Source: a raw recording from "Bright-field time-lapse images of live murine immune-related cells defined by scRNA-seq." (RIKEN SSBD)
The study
Single live mouse cells were filmed in bright field, then isolated by an automated cell picker and profiled by single-cell RNA sequencing, which gave each cell its type. One set covers three cell lines (T cell, leukemia, hematopoietic progenitor); the other covers primary peripheral blood mononuclear cells (CD4+ T, CD8+ T and B cells).

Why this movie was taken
It is one of many recordings pairing a cell's label-free appearance over time with its sequencing-defined type; it was not chosen for a particular event. It shows one primary B cell. No treatment, stimulus or control is recorded; medium, temperature and substrate are unknown. Imaging: Nikon Ti2-E, 20x objective, transmitted light, one focal plane, 30 frames 1 min apart (0 to 29 min). Grey level is optical contrast and depends on focus; there is no reporter. The field is a 32 x 32 µm crop, enlarged 4x to 400 x 400 pixels (0.08 µm per pixel), with fixed contrast and no frames dropped or averaged. The crop appears to be re-centred on the cell in each frame (inferred), so travel across the dish cannot be read.

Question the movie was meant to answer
What do this cell's outline, size, internal texture and optical contrast look like over 29 min, and do any of them change?

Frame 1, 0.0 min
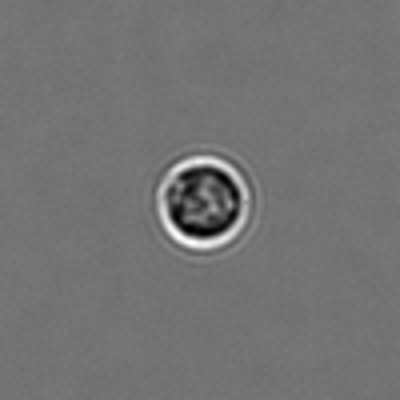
A circulating B cell is a small lymphocyte that carries its antigen receptor on the surface. Until it meets antigen it stays quiescent: a compact nucleus full of condensed chromatin takes up most of the cell, with a thin shell of cytoplasm holding a few mitochondria and few ribosomes. Beneath the membrane, cortical actin and ERM linkers keep the surface taut, and in other work chemokines or adhesive ligands make such cells polarise and crawl, while antigen makes them spread. No stimulus is recorded here, so the movie probes what an isolated B cell does by itself over half an hour, before sequencing gives its identity.

At the start this cell is round and unpolarised, with no lamellipodium, uropod or bleb, as expected of a resting cell that is not spread on its substrate. It measures roughly 6 to 7.5 µm across, depending on where its edge is placed within the diffraction rim, which fits a small, unactivated lymphocyte. The continuous rim suggests an intact cell that still differs in refractive index from the medium. The mottled interior probably combines chromatin clumps with organelles, and it is lopsided: pale patches lie against the membrane on one side, cut off from the rest by a dark band, and the rim is faint beside them. An off-centre nucleus next to a pocket of cytoplasm would look like this, but without a label the nuclear boundary cannot be assigned, and one frame cannot prove viability.

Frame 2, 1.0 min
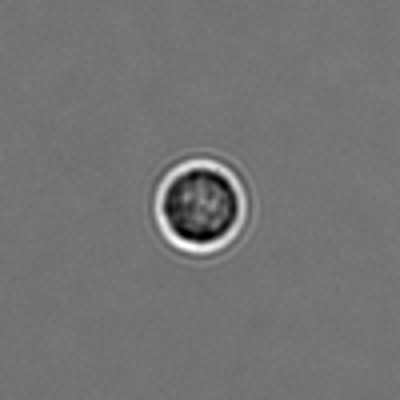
The B cell keeps its resting, rounded form while its contents present a different view to the microscope. Its outline stays circular and about the same width, with no protrusion, bleb or flattening, so the cortex is holding its shape and the cell shows no sign of spreading or polarising.

Inside, the mottling is rearranged within one minute: the pale patches that lay close to the membrane on two sides are gone or displaced, and the texture is now softer and more central. The simplest guess is that a weakly attached cell rolled or tumbled, bringing other chromatin clumps and organelles into the focal plane. A tiny dark spot on the rim, first at one side and now nearer the top, would fit rotation if it is the same surface feature, but two frames cannot establish that. Organelle movement in the thin cytoplasm or a small focus shift could also contribute, so this is not evidence of chromatin remodelling or activation.

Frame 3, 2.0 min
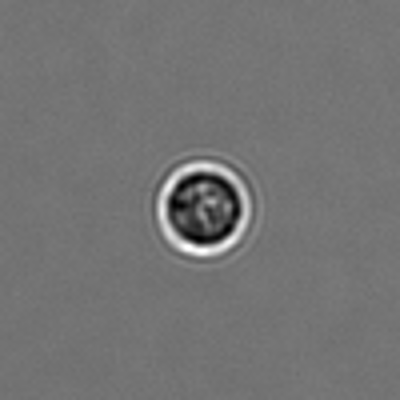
The B cell keeps its compact, unspread form while its visible interior rearranges again. The rim remains round and nearly constant in width, so nothing indicates swelling, polarisation or cortical failure. Inside, a curved pale band now runs through the centre and a dark patch abuts one side, replacing the previous softer mottling.

A second reshuffling within a minute fits continued turning of a weakly held cell. Thermal motion alone could rotate a free sphere this size by tens of degrees per minute in water-like medium, so the cell need not be doing work. In other work, chromatin domains usually wander less than a micrometre in this time, making wholesale nuclear reorganisation less likely. Nuclear rotation or organelle movement remains possible, and a slight focus shift may sharpen the texture. The small rim spot can no longer be identified, so it neither confirms rotation nor gives its direction.

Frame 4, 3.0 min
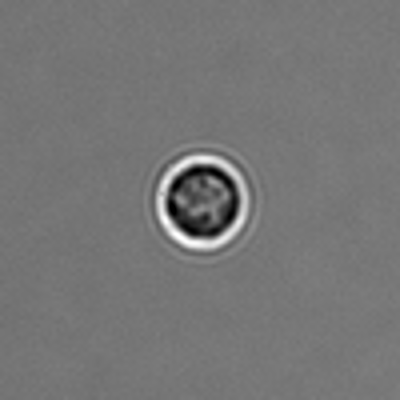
The B cell still keeps a taut, rounded surface while its interior presents a third new arrangement, so its outline and visible texture are changing independently. Its diameter is unchanged within the blur of the edge, and no bleb, lamellipodium or uropod forms. The faint facets along its border are about the size of the original camera pixels, so they are not evidence of cortical contraction.

The curved central band and the dark patch at one side are gone. A branching pale texture now lies mostly in one half, with a dark spot and a broader dark margin opposite. Turning remains the simplest explanation: an off-centre nucleus or clustered organelles would look lopsided from some angles, though neither can be identified here. Internal movement or a focus change could still contribute.

A faint rim spot is visible again, but its intermittent appearance makes it a poor rotation marker; it could be debris outside the cell.

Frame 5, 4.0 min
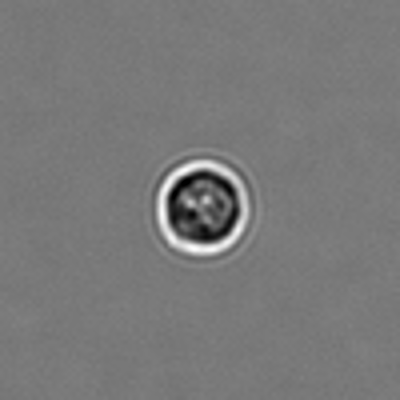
The B cell remains rounded and unspread while its interior shows yet another arrangement, so four successive one-minute steps have each reshuffled the texture without changing cell size. The branching pale texture has given way to two compact bright foci near the middle, a dark patch beside them and a pale arc along the opposite side. Continued turning of a weakly held cell still fits best. The foci could be organelles or gaps between chromatin clumps acting as tiny lenses, and the arc might be part of the nuclear edge, but both are guesses.

The surface is slightly less regular: the rim forms a small corner at one site. This could be a microvillus cluster, a tiny cortical bulge or an attached particle, but it is near the camera's pixel size and seen only once, so it is not evidence of blebbing or polarisation. The earlier rim spot is no longer at its previous place; if it has become this corner, it travelled roughly 60° around the edge, but the interior shows no clearly matching turn within the image plane.

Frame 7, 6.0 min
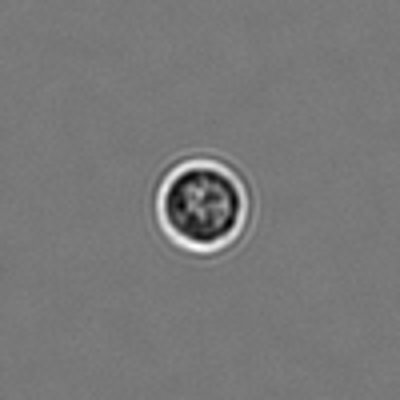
The B cell stays compact while its interior first holds its arrangement and then shifts. The two bright foci, the dark patch beside them and the pale arc all survive to 5 min, turned together by only about 10° clockwise, the first time the texture has survived a one-minute step. The 5 min view also resembles the opening one turned roughly 65° counterclockwise: the grey pocket that lay against one side at 0 min now sits at the lower membrane, with a faint rim beside it as before. A returning layout favours a lasting internal structure that the cell, or its nucleus, carries round as one body, over remodelling of its contents. By 6 min the texture has become a branching pale pattern with a dark patch nearer the membrane, and no turn within the image plane links it clearly to 5 min, so tilting or internal movement probably contributes.

A pause followed by a shift is compatible with random thermal turning or with brief sticking to the substrate.

The rim corner was not a one-frame feature: slight unevenness lingers along the same lower part of the edge, next to the grey pocket at 5 min. Cell width changes by less than 0.2 µm and no bleb or lamellipodium forms, so there is still no sign of activation.

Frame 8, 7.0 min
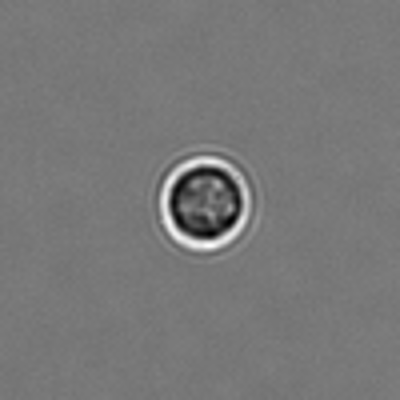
The B cell holds its rounded, unspread form while its interior changes again, so the brief stability around 5 min did not mark lasting attachment. The branching pale pattern and the dark patches near the membrane and beside the centre have given way to a softer, greyer middle with separate pale foci near its margin, inside a thicker, more even dark border. Turning could bring a different part of the nucleus and its surrounding organelles into view, but the lower contrast and smoother border suggest that a small change in the cell's height relative to focus also contributes. Chromatin decondensation would not be a safe reading.

Two tiny marks now sit on nearly opposite sides of the rim, which could be microvillus clusters or attached particles. Neither can be traced from the previous minute, so they do not establish rotation. The lower edge remains slightly uneven, but width is essentially unchanged and no bleb or lamellipodium forms, leaving no visible sign of activation or cortical failure.

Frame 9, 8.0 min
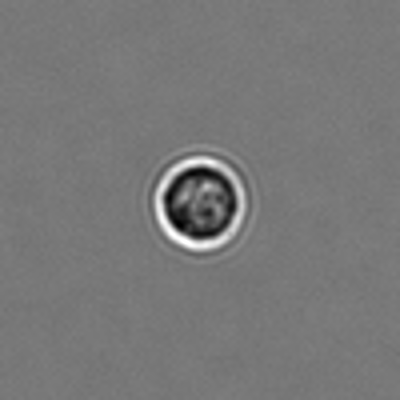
The B cell keeps its compact, unspread form while another view of its contents comes into focus. A pale elongated patch now lies along one side, separated by a dark seam from a rounded, pale-edged area containing several dark spots. This lopsided layout could place organelles or cytoplasm beside an off-centre nucleus, with chromatin clumps as the spots, but that is a guess. Crisper internal contrast within a minute supports the earlier suspicion that height or focus contributed to the soft view at 7 min.

A single rim mark now sits about a quarter turn clockwise from one of the previous two, and the dark margin has shifted in roughly the same direction by a similar amount. Together they hint at whole-cell turning in the image plane, but the second mark is gone and several central features do not match, so tilting or internal movement may also contribute. With width steady and no bleb or lamellipodium, the B cell shows no sign of activation.

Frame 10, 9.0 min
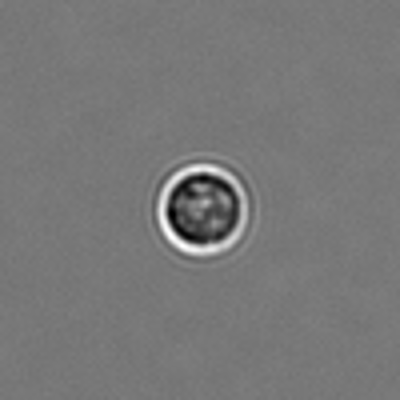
The B cell stays rounded and unspread while its contents shift again, this time in a way that partly continues the turn suspected at 8 min. A pale patch now lies under the top edge with a dark spot beside it. If this is the elongated patch that lay along one side, it has moved roughly 50-60° clockwise. A small notch in the lower dark border sits about 30° clockwise of the previous rim mark, so the two candidate markers agree in direction but not in amount. The rounded area with dark spots is gone, replaced by a pale central focus and separate pale patches around it. Rotation in the image plane alone cannot explain this, and tilting of a weakly held cell probably contributes, with organelle movement or a focus change still possible.

The uneven lower edge has smoothed, which fits a surface feature turning out of view better than a lasting bulge. Cell width is steady and no bleb or lamellipodium forms, so activation remains unsupported.

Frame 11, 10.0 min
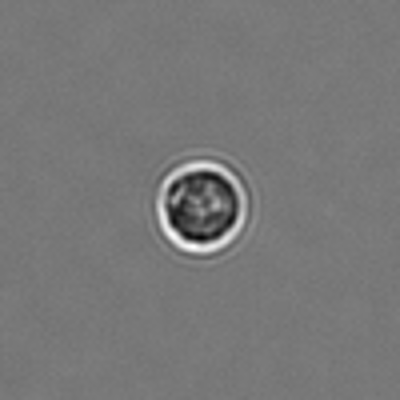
The B cell may have turned back the other way. The pale patch near the membrane and the dark area beside it can be matched to new positions about 55° counterclockwise, and the pale focus near the centre and the two pale patches opposite can be fitted to a similar turn. Taken as a whole, though, the interior agrees only marginally with such a turn, less well than it did across the 4-5 min pause, so much of the change is probably tilt, with focus or organelle movement possible. The patch is now a narrow streak lying in a pocket against the membrane, and the rim is faint beside it, as it was beside the pocket at 0 min. This fits a lasting asymmetry seen from another angle.

The reversal, if real, weakens the idea of a sustained clockwise turn raised at 8-9 min and fits random thermal rotation better, although one frame per minute cannot exclude a larger turn in either direction.

The notch in the lower border cannot be followed, and slight unevenness has returned along the lower edge, too small to call a bleb. Cell width is steady with no lamellipodium or uropod, so the B cell still looks quiescent.

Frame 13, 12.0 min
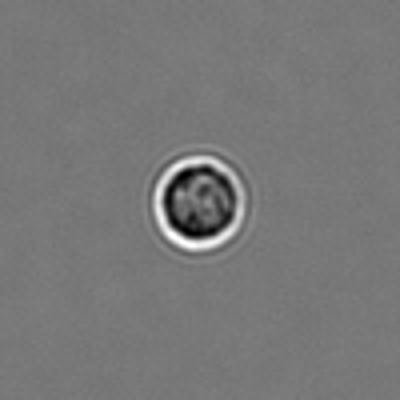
The B cell seems to tumble into new views, and the whole-cell turn suggested at 10 min does not continue as a simple in-plane rotation. By 11 min the pale streak near the membrane has vanished and branching pale patches occupy the middle. A minute later these give way to a pale arc curving around a dark spot, inside a thicker dark border. Out-of-plane turning would explain losing the streak. The heavier border may mean that the cell's height relative to focus changed too, although the interior is no softer at 12 min than at 11 min, so focus alone is a poor explanation.

Surface irregularities also come and go: small corners on the lower and side edges at 11 min are followed by a shallow bump on the upper edge. They could be microvillus clusters or attached particles carried around, but none can be matched to an interior feature. Apparent width rises by only about 0.15 µm, less than one camera pixel, so swelling is unsupported. No growing bleb or lamellipodium appears.

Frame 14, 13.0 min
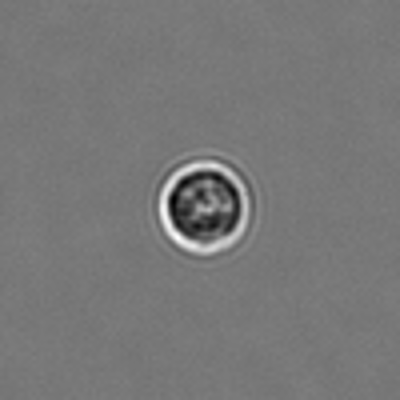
The B cell stays compact while its contents turn or move into another view, and this time the change does not behave like a rigid turn in the image plane. If the dark spot above the centre is the same structure, it has shifted roughly 35-40° counterclockwise, yet a pale patch near the membrane and the dark area opposite it have stayed close to where they were. Tilting of a loosely held cell could bring up the new bright branched patch in the middle, and organelle movement around the nucleus could contribute. The crisper texture and thinner dark border also suggest that the cell's height relative to focus has changed back.

Apparent width has fallen slightly, so the small rise at 12 min was probably optical rather than swelling. The shallow bump on the upper edge is gone, and a small point now marks the lower edge. It lies near the camera's pixel size and cannot be matched to the bump, so it is not evidence of blebbing. The cell shows no lamellipodium or uropod, and activation remains unsupported.

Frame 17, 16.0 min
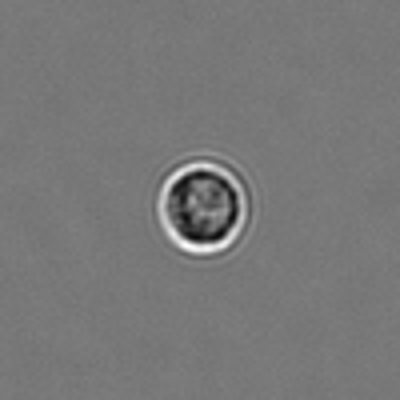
The B cell keeps turning, and by 16 min it has come back close to a view it showed ten minutes earlier. Much of the 16 min interior matches the 6 min one turned about 25° clockwise, including the dark patches along one side and the pale branching centre. That is hard to explain by progressive chromatin remodelling and favours tumbling of a lasting internal structure, by the whole cell or by the nucleus within it. The view is lopsided: a rounded, paler area with a few dark spots lies off-centre, with a dark curved seam and then a grey strip between it and the membrane, where the rim is faint. The layout recalls the one at 8 min, but the detail does not match that frame. An eccentric nucleus beside a pocket of cytoplasm would fit, still a guess without a label.

The route there was not a smooth turn: dark patches filled the lower half at 14 min, then pale streaks and a dark spot against the lower membrane at 15 min, with few features traceable between minutes. Tilting with some focus change or organelle movement remains likely.

The lower-edge point seen at 13 min is gone, and a slight kink at 15 min has largely smoothed out, so neither grew into a bleb. Width wavers by about 0.2 µm, less than one camera pixel, and no lamellipodium or uropod forms, consistent with continued quiescence.

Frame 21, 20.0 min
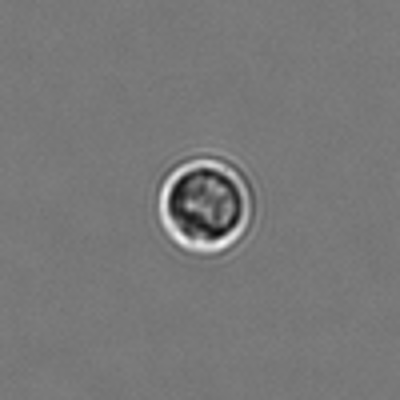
The B cell keeps tumbling through different views, one of which has been seen before. At 19 min the dark spot above the centre, the pale patches around it and the dark lower part closely match the 13 min interior turned about 15° clockwise, so the internal structure has outlasted six minutes of reshuffling. By 20 min a larger pale area with dark patches is set off by a thick dark seam from a small grey-pale pocket against the lower membrane, where the normally bright rim is interrupted. At 16 min a similar seam lay along one side; if it is the same structure, its net turn is roughly 45-60° counterclockwise, though the rest of the texture supports this only weakly. The asymmetry is probably lasting, and an eccentric nucleus beside organelle-bearing cytoplasm would explain it.

The layout was lost in between: faint curved bands at 17 min, small pale foci at 18 min, then coarse patches at 19 min. This favours tilting, with focus perhaps contributing to the soft views at 17 and 18 min.

A rim speck appears at 19 min and another lies about 45-50° counterclockwise at 20 min. They may be one surface particle, but the interior does not clearly turn with it. Width is steady and no bleb or lamellipodium forms, so activation remains unsupported.

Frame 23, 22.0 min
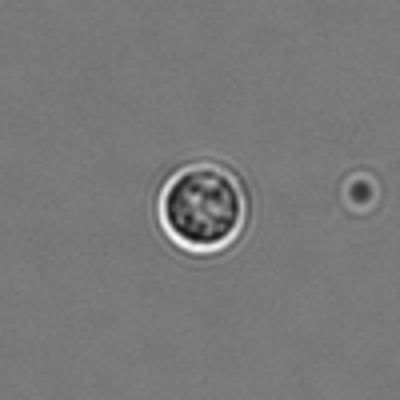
The B cell loses the lopsided layout of 20 min and, after an unfamiliar view, probably tumbles back to one from early in the recording. By 21 min the dark seam and the pocket beneath it have given way to fine mottling. By 22 min this is coarser, with several distinct dark spots, probably chromatin clumps or organelles, and the interior resembles the 4-5 min view turned by about 150-160°. The match is moderate, but both of those frames agree on the turn. If it is right, the internal pattern has lasted some 17 minutes, which fits a turning body better than remodelling.

A tiny irregularity stays at nearly the same place on the upper rim from 20 to 22 min. If it is one surface feature, the cell barely turned in the image plane between these frames, leaving tilt or internal movement to explain the new views. Apparent width falls by about 0.15 µm, less than one camera pixel, too little to claim shrinkage.

A separate body about 2 µm across appears some 13 µm away at 22 min. It could be a drifting platelet or debris, or the cell may have moved toward it in this re-centred crop. No budding or bleb is seen, so it is not evidence of fragmentation.

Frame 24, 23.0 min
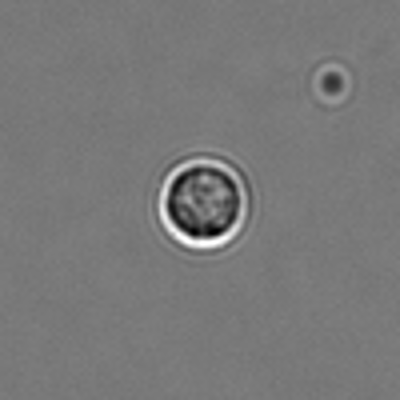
The B cell keeps its rounded, unspread form while its contents turn or tilt into another view that has probably been seen before. The distinct dark spots have given way to softer grey mottling inside a thicker dark margin, with two dark patches flanking a narrow pale gap at the lower membrane. The interior matches the 7 min view turned about 30° clockwise, and that view was also soft inside a thick margin, so the softness may partly belong to this face of the cell and not only to focus. No consistent in-plane turn links this layout to the one a minute earlier, and the upper rim irregularity is gone, so out-of-plane tumbling is likely. The neighbouring small body keeps nearly the same size and contrast, which also makes a shared focus shift less likely, although the cell could have changed height on its own.

That body has moved about 9 µm relative to the cell and now lies about 14 µm away. Free thermal motion of a 2 µm particle and a cell could produce such a step in a minute, with or without drift, so it shows neither attraction nor contact. The same thermal forces plausibly tumble the B cell. Width is steady, and no bleb or lamellipodium forms.

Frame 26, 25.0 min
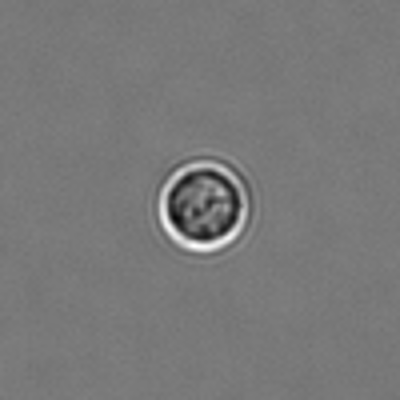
The B cell stays round and unspread while it keeps tumbling, and by 24 min it again shows an earlier face. The two dark patches at the lower membrane are gone, and two dark patches now lie along one side, below and beside bright foci. They do not look like the same pair carried round, because the rest of the interior does not follow. Instead the whole view closely matches the 8 min one turned about 20° clockwise, down to the pale patch, the dark area below it and the dark spots in the paler part. A pattern that returns after 16 minutes must have persisted while out of view, so turning of the cell or its nucleus explains the changing texture better than chromatin remodelling. By 25 min a branching dark band crosses the middle, and a pale patch beside it may be the only feature carried over. No steady direction of turning emerges.

A speck appears on the rim at 25 min, too small and brief to call a bleb. Width is unchanged and no lamellipodium or uropod forms, leaving activation unsupported.

The neighbouring body moves about 8 µm relative to the cell by 24 min, to roughly 17 µm away, and is out of view by 25 min. It never touched the B cell in the frames recorded. This step too is within thermal range, but it runs in nearly the same direction as the last, so drift or flow may contribute.

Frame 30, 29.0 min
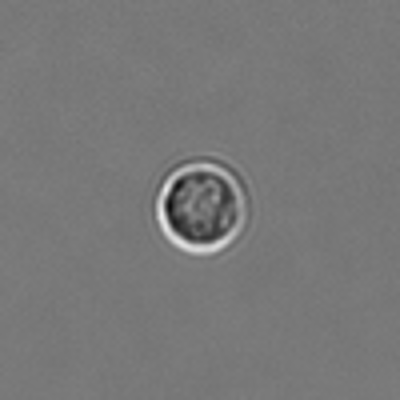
The B cell ends the recording as it began, compact and unspread, after more tumbling. From 25 to 26 min most of the interior is carried round by about 25° counterclockwise as one body, the clearest minute-to-minute turn since 4-5 min. The 25 min rim speck does not travel with it and is gone, so it was probably a loose particle. A dark centre lies between pale patches at 27 min. The finer mottling at 28 min has the same layout as at 24 min turned roughly 110° clockwise, another return of an earlier face. By 29 min a rounded, pale-edged area with dark spots fills most of the cell, and a dark seam separates it from a narrow pocket with a bright focus against one side. The layout resembles those at 0, 16 and 20 min, but its detail cannot be matched to them, so an eccentric nucleus beside organelle-bearing cytoplasm stays a guess.

The border is faint beside the pocket, more than the fixed lighting across this cell explains, as it was at 0, 10 and 16 min. The edge there may differ less from the medium in refractive index. That need not mean that the nucleus is the denser part: in human cell lines the nucleoplasm is less dense than the cytoplasm (PMC7732746).

The cell's rim and inner contrast are now the weakest of the recording, ending a gradual fall over the half hour. The outer width has slipped from about 7.4 to 7.1 µm while the inner edge of the rim has barely moved. A shift in focus, or a small fall in refractive index, fits this better than shrinkage. No bleb or lamellipodium forms, consistent with a quiescent, loosely held cell, though not proof of viability.

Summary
A resting B cell keeps a compact nucleus inside a thin cytoplasm, under a surface that cortical actin and its membrane linkers are known to keep taut. Through 29 min this cell stays round and unspread, about 7.4 µm across the outer rim early on and 7.1 µm at the end, with no sustained bleb, lamellipodium or uropod. Its interior view changes almost every minute, but earlier views come back: 5 min resembles 0 min, 16 min resembles 6 min, 19 min resembles 13 min, 22 min resembles 4-5 min, 23 min resembles 7 min, and 24 and 28 min resemble 8 min, each turned within the image plane. These matches are closer than any found between this cell and another B cell from the same plate. A lasting internal structure is therefore being turned round, by tumbling of a loosely held cell or of its nucleus, and remodelling is unlikely to be the main cause. Small turns can be followed directly from 4 to 5 min (about 10° clockwise) and from 25 to 26 min (about 25° counterclockwise). At 0, 16, 20 and 29 min a dark band sets a larger area apart from a small pocket at the membrane, perhaps an eccentric nucleus beside organelle-bearing cytoplasm. Small rim irregularities come and go without growing. A separate body of about 2 µm passes at 22-24 min without touching the cell. Nothing indicates activation, but viability is unproven.

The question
The movie answers partly. The outline stays circular throughout. Apparent outer width slips by about 0.3 µm, one camera pixel, while the inner edge of the rim stays near 5.8 µm, so shrinkage is not shown. Internal texture clearly changes, and the returning views show that much of this is a change of angle, although one unlabelled focal plane cannot tell rotation of the whole cell from rotation of its nucleus. Optical contrast falls gradually: the rim loses about a quarter of its strength, more by the last two minutes, and the interior is softest at 28-29 min, with passing soft views at 1, 7, 11, 17-18 and 23 min. The rim of another B cell from the same plate also weakens, while that of one from a different plate does not, so focus or a condition shared within the plate is likelier than a change peculiar to this cell. The rim is brightest on the same lower side throughout, and that side is also bright in the other cell from this plate, which suggests illumination. After allowing for that, the rim is still faint beside the pocket at 0, 10, 16 and 29 min. Two other B cells in the set also stay round, whereas a CD4+ T cell from another plate pushes out and withdraws protrusions within minutes, so the imaging itself need not stop lymphocytes from moving.

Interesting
1. The lopsided layout may be a lasting polarity, with the nucleus on one side and perhaps the mitochondria on the other. In resting lymphocytes actin tethers the centrosome to the nucleus (PMC4802043), so it could mark the same axis. I am fairly confident that a durable internal structure persists, less sure that the pocket is the same one each time, and have little confidence in its identity. Nuclear and mitochondrial dyes with fast z-stacks would test it.

2. The turning is irregular. Thermal motion could rotate a free sphere this size by about 40° around each axis in a minute, enough to make most one-minute steps untraceable, and the 4-5 min pause might be chance or brief adhesion. I am confident of tumbling, but not of its cause. Imaging every second, with surface beads, changed medium viscosity, or fixed cells and an adhesive coating as controls, would separate passive from active turning.

3. The passing body is the size of a small particle or platelet. Its two recorded steps run in nearly the same direction, so it may have been drifting. If platelets travel with these cells, they could add platelet transcripts to a picked B cell's profile. This is a weak guess, since no contact was recorded. CD41 staining and a check for Pf4 and Ppbp reads would test it.

